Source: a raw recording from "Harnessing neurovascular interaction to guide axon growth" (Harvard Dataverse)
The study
The authors grow microvessels from human brain endothelial cells (hCMEC/D3, unlabelled) and GFP-labelled human brain vascular pericytes in a collagen/hyaluronan hydrogel inside a microfluidic device, with or without interstitial flow, and test vessel alignment, barrier function and the relation of vessels to axons. No neurons or axons are described in this assay.

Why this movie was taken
It is one of many fields in the barrier assay. 4-kDa FITC-dextran is perfused through the gel, outside the vessels, with or without thrombin (10 U/mL), while single confocal planes are imaged at several stage positions. The file name indicates static culture and names no thrombin; day 5 is according to the paper. Grey is 488 nm fluorescence: GFP (bright cells) and dextran (diffuse) share one channel, and dye-excluding cells or lumens would look dark. 59 frames, 61.1 s apart, 0 to 59.1 min; 0.82 µm/pixel. Time 0 is the first frame; perfusion onset and pump rate are unrecorded. Smoothed, shrunk, fixed contrast, gamma 0.7, not registered: gel or focus drift can shift cells or take them out of the plane. Abrupt view changes or horizontal seams are artefacts. The field need not contain a lumen.

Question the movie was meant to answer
How does fluorescence change over time in the gel and in any vessel lumen in the plane?

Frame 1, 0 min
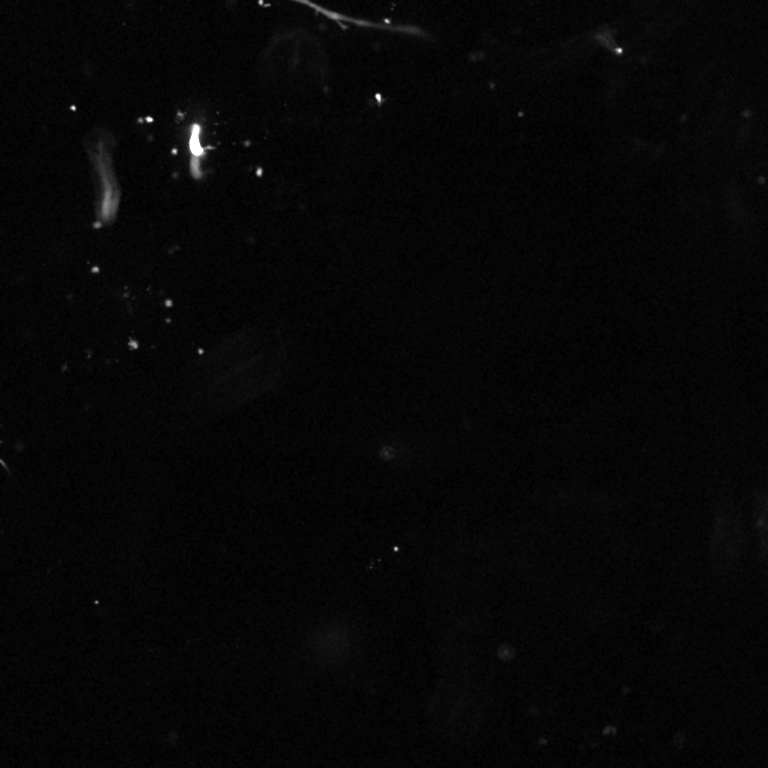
Brain endothelial cells in this gel are meant to assemble into tubes sealed by tight junctions, while pericytes settle against them, share basement membrane and, in brain capillaries, help keep junctions tight and transcytosis low (pericyte-deficient mice leak through raised transcytosis, PMC12024798). The assay probes that barrier from the outside. Small 4-kDa dextran, about 2.5 to 3 nm across (a 3-kDa dextran has a 1.2-nm radius, PMC3821608), should pass easily through the hydrated collagen/hyaluronan mesh, but reaches a sealed lumen only by crossing the endothelium. A tight vessel would therefore stay dark while the gel brightens, and a leaky one would fill. Thrombin, which loosens junctions by driving actomyosin contraction, is not named for this field.

At present the matrix holds little or no detectable dye: the gel between cells is almost black, including the whole enlarged region, so barrier function cannot yet be read. What shows is mainly GFP. One pericyte extends a long, thin, slightly branched process, and others are elongated or compact, as expected of cells spreading in a soft 3D matrix. The scattered bright specks are probably cell fragments or vesicles, and the faint hazy shapes are probably cells lying out of the plane. Unlabelled endothelium is invisible against dye-free gel, so a vessel could be here undetected, or absent.

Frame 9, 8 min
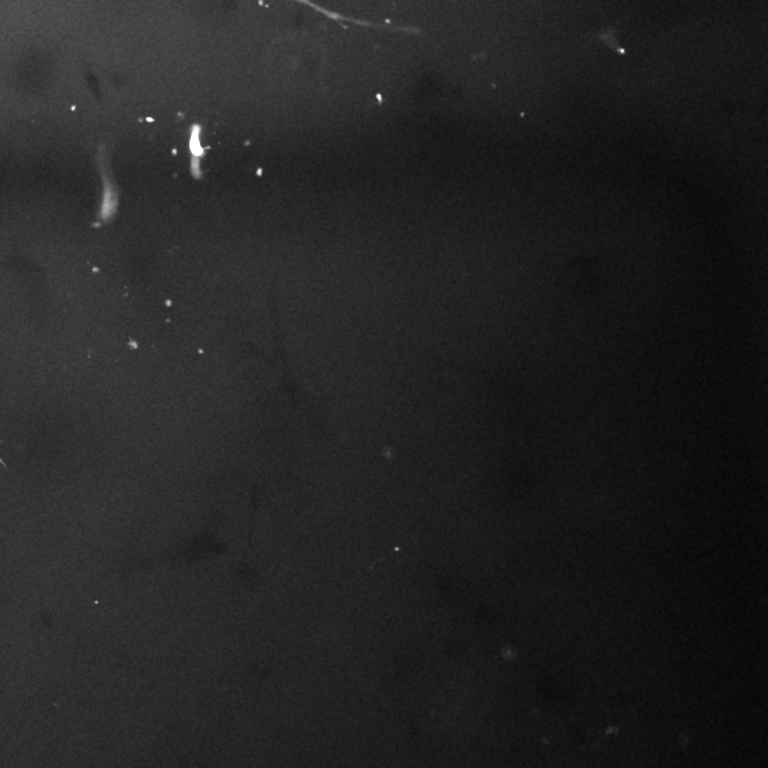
Dextran is now moving into the matrix. The gel first lifts from black by about 2 min, on the side with the bright compact pericytes, and keeps brightening to 8 min, when the far side inside the band holds only about a quarter of the near-side signal. This smooth gradient, rather than a sharp front, fits a small tracer spreading through open collagen/hyaluronan mesh. With the roughly 150 µm²/s reported for 4-kDa dextran in water (PMC3821608), diffusion over several minutes could carry it a few hundred micrometres, though perfusion-driven flow may contribute.

As dye fills the gel, dye-excluding bodies emerge in negative: a spindle-like shape with a tapering extension, a faint branched streak and several soft patches. Intact plasma membranes keep out dextran, so these are probably unlabelled endothelial cells, some outside the plane. A closed, dye-free lumen would also look dark, but none has a resolvable wall, so barrier tightness remains unreadable. The broad band beside the bright pericyte is already about half as bright as the gel on either side, but too diffuse to call a vessel.

The GFP pericytes hold their positions, with no clear contraction or migration.

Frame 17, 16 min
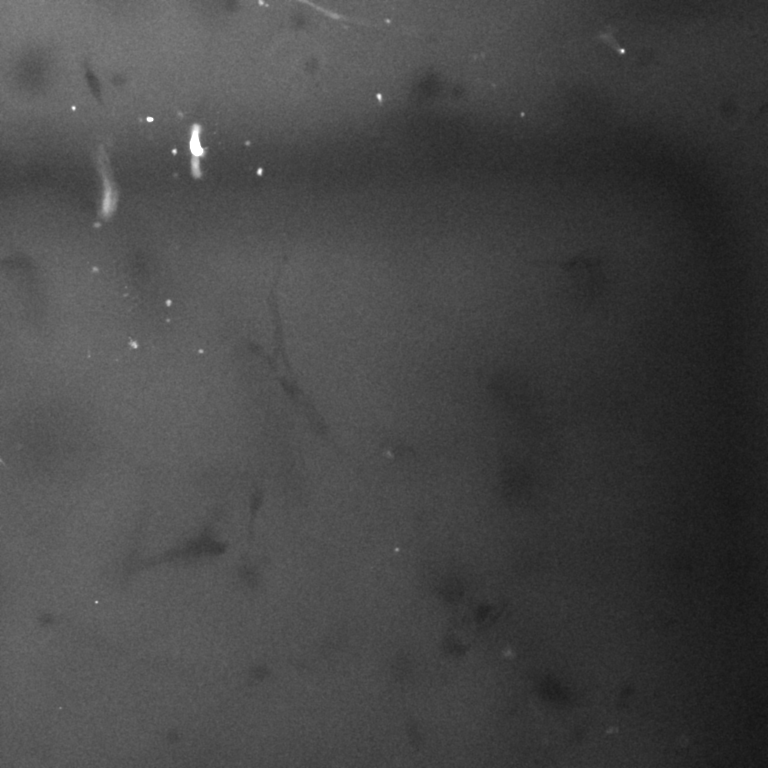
The dextran keeps spreading through the collagen/hyaluronan matrix, and the gel brightens steadily from 8 to 16 min. It remains brightest on the side of the compact pericytes, while the far side still holds only about 40% of the near-side signal, so the tracer has not equilibrated.

The excluded cells now read more clearly: a forked cell with long, thin processes, the spindle with its tapering extension, a smaller spindle and a cluster of rounded bodies. They stay dark as the gel around them brightens, so their membranes are probably intact. Their elongated, branching shapes suit endothelial cells spreading as single cells or short strands, though pericytes lacking GFP could look the same. None shows a wall around a lumen, so barrier tightness still cannot be judged.

The broad band brightens in step with the gel on both sides, staying at about 55% of it, and bends round a corner. A closed compartment filling late would start darker and catch up; a fixed fraction suggests a device feature shading the gel, or an out-of-plane structure, more than a vessel.

The long pericyte process fades along its length, most at the tip, while the hazy pericyte beside the band keeps its brightness above the gel. Slow, local depth drift is the likeliest cause, perhaps with dye displaced by the cell; nothing shows the process shortening.

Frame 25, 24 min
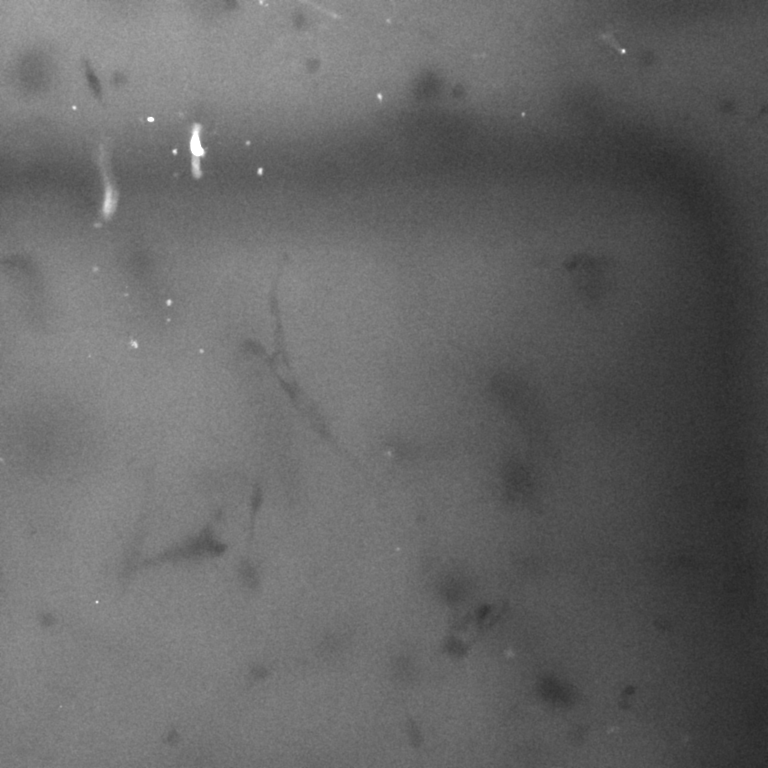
Dextran continues to load the collagen/hyaluronan matrix, and the gel brightens steadily from 16 to 24 min. The far side is now clearly filling too but has only about half the near-side signal, so the tracer is still arriving and has not equilibrated.

The dye-excluding cells stay dark against this brighter gel, about 20 min after dye first appeared, which strengthens the case for intact membranes. The forked cell's lower process can now be traced further along a fine tip, and the rounded cluster separates into several bodies. Rising contrast, perhaps with slight focus drift, probably reveals these details, since the cell bodies keep their places and no growth or migration is evident. No continuous endothelial wall encloses a lumen, so barrier tightness remains unreadable.

The broad band keeps its position, its bend and its fixed fraction of the surrounding gel's brightness. Its brightening should not be read as leakage into a vessel.

The pericyte's long process and some specks near it lose most of their remaining signal above the gel, while the hazy pericyte beside the band and other specks hold theirs. Bleaching should dim all of them, and dye background would only be added to each, so slow depth drift away from this process is favoured over retraction. The compact pericytes stay put.

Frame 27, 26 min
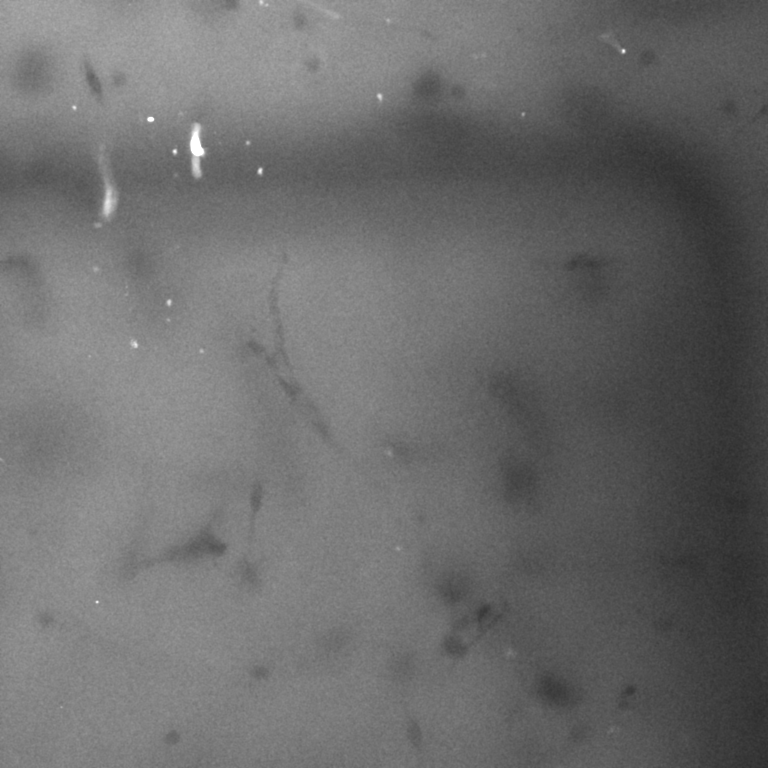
Dextran keeps loading the collagen/hyaluronan matrix at nearly its earlier pace: over these two minutes the near-side gel gains about 8% and the far side about 11%, rising with every frame. The gradient persists, with the far side still only about half as bright.

The forked cell's fine lower tip fades by 26 min while its upper-left arm becomes crisper. The dark cell near the bend of the band and the rounded cluster also change in sharpness. Several separate cells changing together, without their bodies moving, points to a slight shift of the focal plane or gel rather than retraction.

The excluded cells remain dark against the dye, so their membranes still appear to keep dextran out. The small spindle keeps its thin process toward the rounded body below it, but contact between them cannot be established. The GFP pericytes hold their shape and position, and no walled lumen has come into view, so endothelial barrier function stays untested here.

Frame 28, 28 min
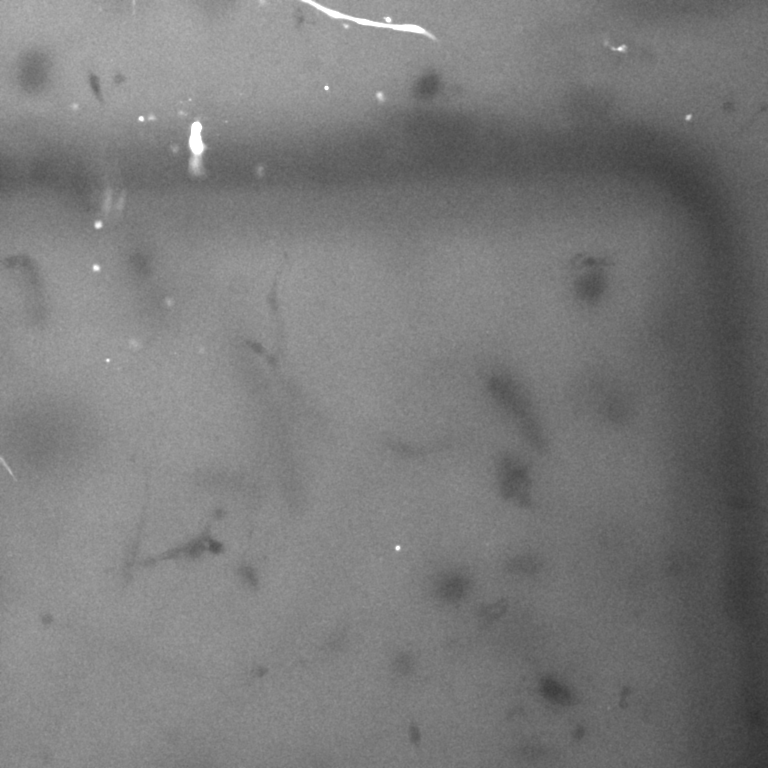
The plane of focus has moved within the gel in a single one-minute step, so this interval shows the cells at another depth, not a sudden response by them. A companion field labelled as the same static sample jumps at the same frame, as a common stage or focus change would make it do. The long pericyte process returns bright, sharp and with its tapered tip, while the dimmer pericyte beside the band blurs almost away. Among the dye-excluding cells, the forked cell's lower arm and the small spindle fade, while an elongated body and the irregular body below it sharpen. Such opposite changes are too fast for regrowth and retraction, and the reappearance shows that the process had drifted out of the plane rather than retracted.

The far-side gel also jumps, by about ten times its usual gain per minute, whereas the near side gains only two to three times its usual amount. Most of that jump therefore belongs to the new depth, not to a surge of dextran.

The newly sharp bodies still exclude dye, consistent with intact membranes. The elongated one could be a cell or a short endothelial strand. Beneath the fading forked cell, a much longer soft-edged dark body becomes easier to see; it could be an endothelial strand out of the plane. Neither has a resolvable wall or lumen, so barrier function remains untested.

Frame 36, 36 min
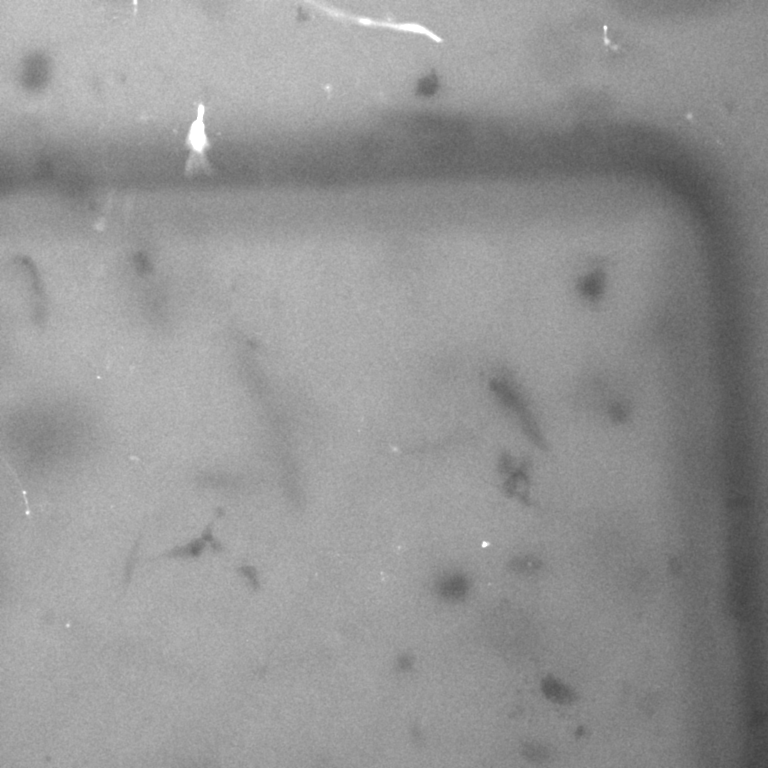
Dextran keeps loading the collagen/hyaluronan matrix: the gel brightens steadily from 29 to 36 min. Inside the bend of the band the gradient has flattened but not vanished: the far side still has about a quarter to a third less signal than the near side, so this area is not yet at equilibrium. The dimmer strip along the band's far arm is probably partly the band's own shading.

Most shape changes are again depth effects. The compact pericyte gains a pointed process and splayed base abruptly by 29 min, just as a thin excluded cell vanishes. That favours a newly sectioned part of a polarised pericyte over rapid outgrowth. From 29 to 36 min its point fills in and its base resolves gradually into two legs, by slow depth drift or slight spreading. A fine, beaded GFP process likewise comes into view at the near edge.

The forked cell has left the plane. In its place lies a soft, dark, slightly bent body about 150 µm long and 25 µm wide, which could be an out-of-focus endothelial strand. The spindle's tapering extension now looks separate from the slender dark cell it seemed to meet, so these may be two neighbouring cells. The elongated body sharpens to a tapered spindle, and the one below it to an irregular shape with a small loop. All still exclude dextran, consistent with intact membranes, but none encloses a resolvable lumen, so endothelial barrier function remains untested.

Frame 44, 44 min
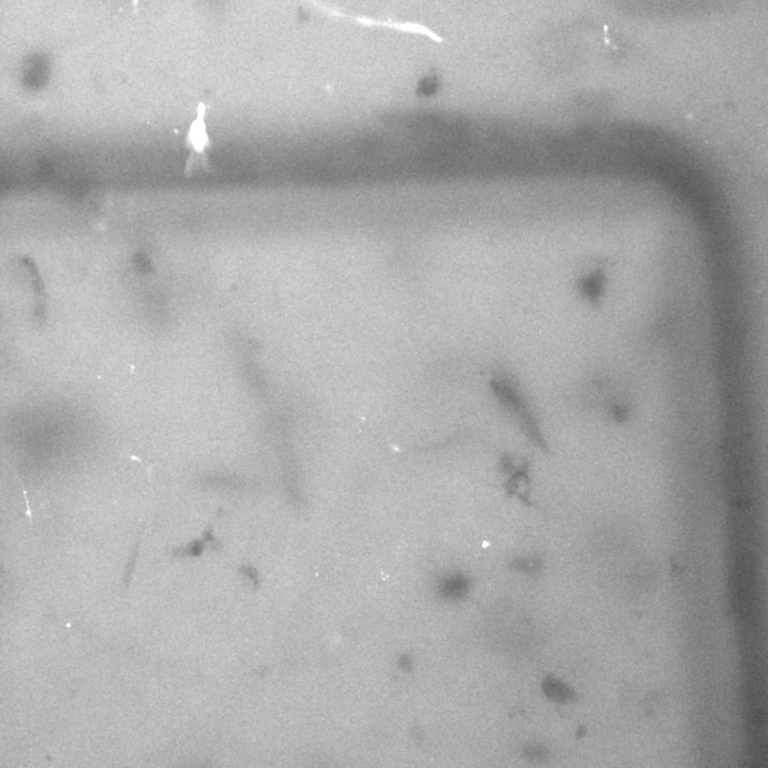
The matrix is still taking up dextran. Between 36 and 44 min the gel gains about 20% on the near side and about 27% toward the far lower part inside the bend, so the gradient is still flattening while the overall level climbs. The near-side gain per minute is a little lower than before, as expected when the gel approaches the concentration supplied to it, or if that supply itself is levelling.

The excluded cells hold their places and stay darker than the gel, so their membranes still appear to keep dextran out. The spindle's thin left extension fades and looks shorter, as does the slender cell beside it; with several specks and a GFP fragment sharpening nearby, slow depth drift is likelier than retraction, though slight retraction cannot be ruled out. The long soft body keeps its place and becomes slightly crisper, but shows no wall. The knotted body's loop, already visible at 36 min, becomes crisper around a paler centre that stays slightly dimmer than the gel and rises with it, possibly gel between curled processes or light from other depths. It cannot be called a lumen, so barrier function remains untested.

The GFP pericytes show no clear contraction or migration.

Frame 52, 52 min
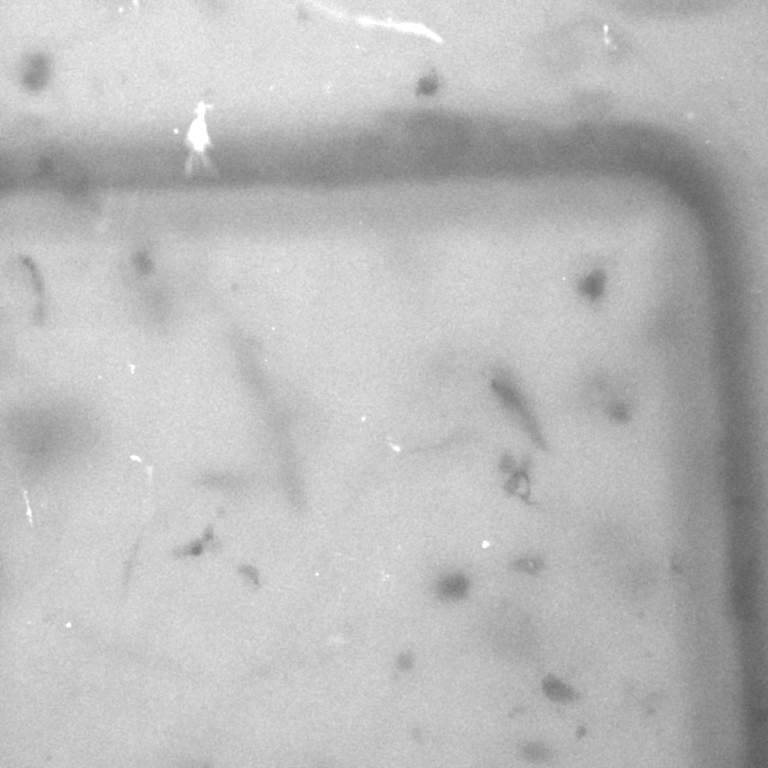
Dextran is still entering the collagen/hyaluronan matrix: from 44 to 52 min the near-side gel gains about 12% and the far lower region inside the bend about 17%, more slowly than before but with no plateau. The band holds its fixed fraction of the gel brightness beside it, so it reports shading rather than a slowly filling compartment. Supply and spreading have not reached steady state even about 50 min after dye first appeared.

The excluded spindle, rounded cells and slender curved cell keep their places and remain darker than the gel, so nothing suggests their membranes have become permeable. The centre of the knotted body's loop rises in step with the gel, staying slightly dimmer than it. That fits a gap open to dye, or out-of-plane light, better than a sealed dye-free lumen; a leaky lumen cannot be excluded, but no continuous endothelial wall is seen.

A GFP process near the spindle gains a visible bend as a second piece brightens, probably through gradual depth drift. The compact pericyte's tip shows a small side spur, but rising dye also brightens its dim edges, so growth is unproven. A few tiny specks per frame now flash on for about a minute, which could be mobile dye particles or released vesicles. The pericyte bodies stay put, without clear contraction.

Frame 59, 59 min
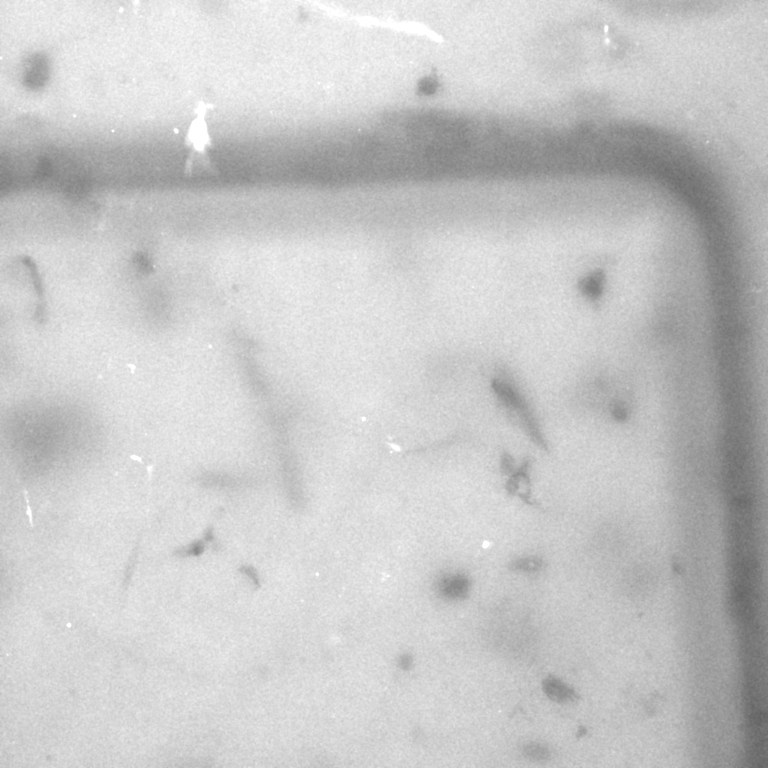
The collagen/hyaluronan matrix is still gaining dextran at the end of the hour: from 52 to 59 min the near-side gel gains about 9% and the far lower region inside the bend about 13%, at almost the same rate as in the preceding interval. The far side is still about 15 to 25% dimmer than the near side. Supply and spreading have therefore not reached a plateau.

The spindle, rounded cells and slender curved cell keep their shapes and stay darker than the gel, so their membranes probably still exclude dye. The knotted body's loop keeps its form, and its paler centre still rises in step with the gel. With no fill-in relative to the gel and no continuous wall, nothing marks it as a vessel lumen. The long soft body also stays dark, without a wall coming into focus.

A handful of the tiniest specks appear for one frame and vanish, about three to eight per minute across the gel inside the bend, while larger ones stay fixed. Brief flashes of this kind fit slow depth drift poorly; small dye particles moving through gel pores are possible, and rare detector events cannot be ruled out.

The pericytes show no clear contraction. This field thus records gel loading, but without an identifiable endothelial lumen it cannot show whether the barrier is tight.

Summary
Pericytes and endothelial cells share a collagen/hyaluronan matrix that lets 4-kDa dextran through, whereas intact membranes and sealed endothelium should hold it back. At 0 min the gel is nearly dye-free and mainly GFP pericytes show. Dextran becomes visible by about 2 min, strongest on the side of the compact pericytes. It then spreads as a smooth gradient, probably by diffusion with some perfusion-driven flow. By 16 min, unlabelled spindles, thin branched cells and rounded bodies stand out because they exclude dye. Those still in the plane stay darker than the gel through 59 min, so their membranes are probably intact. The gel is still gaining dye at the end, by 9 to 13% in the last 7 min.

The plane drifts slowly before 26 min, jumps to another depth in one step between 26 and 28 min, and drifts slightly later. This probably explains most apparent shape changes, including the long pericyte process fading and then returning at 28 min, and the compact pericyte's new point and splayed base. No clear migration or contraction is seen. The bent band keeps about 55% of the brightness of the gel beside it from 8 to 59 min, so it is more likely a device feature shading the gel, or an out-of-plane structure, than a filling vessel.

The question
The movie answers this partly. Gel fluorescence rises from almost black through the whole hour. Near-side loading is fastest at about 8 to 24 min, falls to just over half that rate by 44 min, and then stays nearly steady, with no plateau. The far side inside the bend catches up from about a quarter of the near-side signal at 8 min to roughly 77 to 86% at 59 min, though part of that comes from the focus step. These comparisons assume that the display gamma can be undone; the focus changes and unknown calibration prevent a permeability value. Another static device, perfused at 1 µL/min, made half its rise within about 6 min and was flat by about 42 min, so the slow loading here may reflect delivery or position as much as the gel.

For the lumen, it gives no answer. No endothelial wall enclosing a lumen is identifiable in any frame. The centre of the knotted body's loop (36–59 min) stays slightly dimmer than the gel and rises with it, and the band's brightening should not be read as leakage. Cells excluding dye show membrane integrity, not junction tightness, so barrier function remains untested here.

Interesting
1. Most dye-excluding cells are single spindles, thin branches and rounded bodies, but after the focus step a soft, slightly bent dark body about 150 µm long and 25 µm wide is present out of the sharp plane. It could be an endothelial strand or tube, a chain of cells or a single long cell. Endothelial assembly may be incomplete here, or the plane may miss the vessels; GFP-negative pericytes could look alike. Confidence in identity is low. CD31, PDGFRβ and laminin staining with a z-stack would test this.

2. By 44–59 min, a bright spot meets the end of a faint excluded process, and a bright fragment lies in line with the slender excluded cell. These could be pericyte contacts, endocytosed dextran or chance overlap. A dim fluorescent body lay near the first site before dye arrived, so dextran alone may not explain it. Confidence is low. Red dextran would separate dye from GFP; endothelial membrane labelling in 3D would test contact.

3. From about 47 min, three to eight tiny specks in most frames flash for a single frame, up from two or fewer in most settled earlier frames; a companion field shows no such rise. Mobile dye particles, vesicles and rare detector events all fit. Confidence is low. Faster imaging, cell-free gels and lysosome labelling would distinguish them.

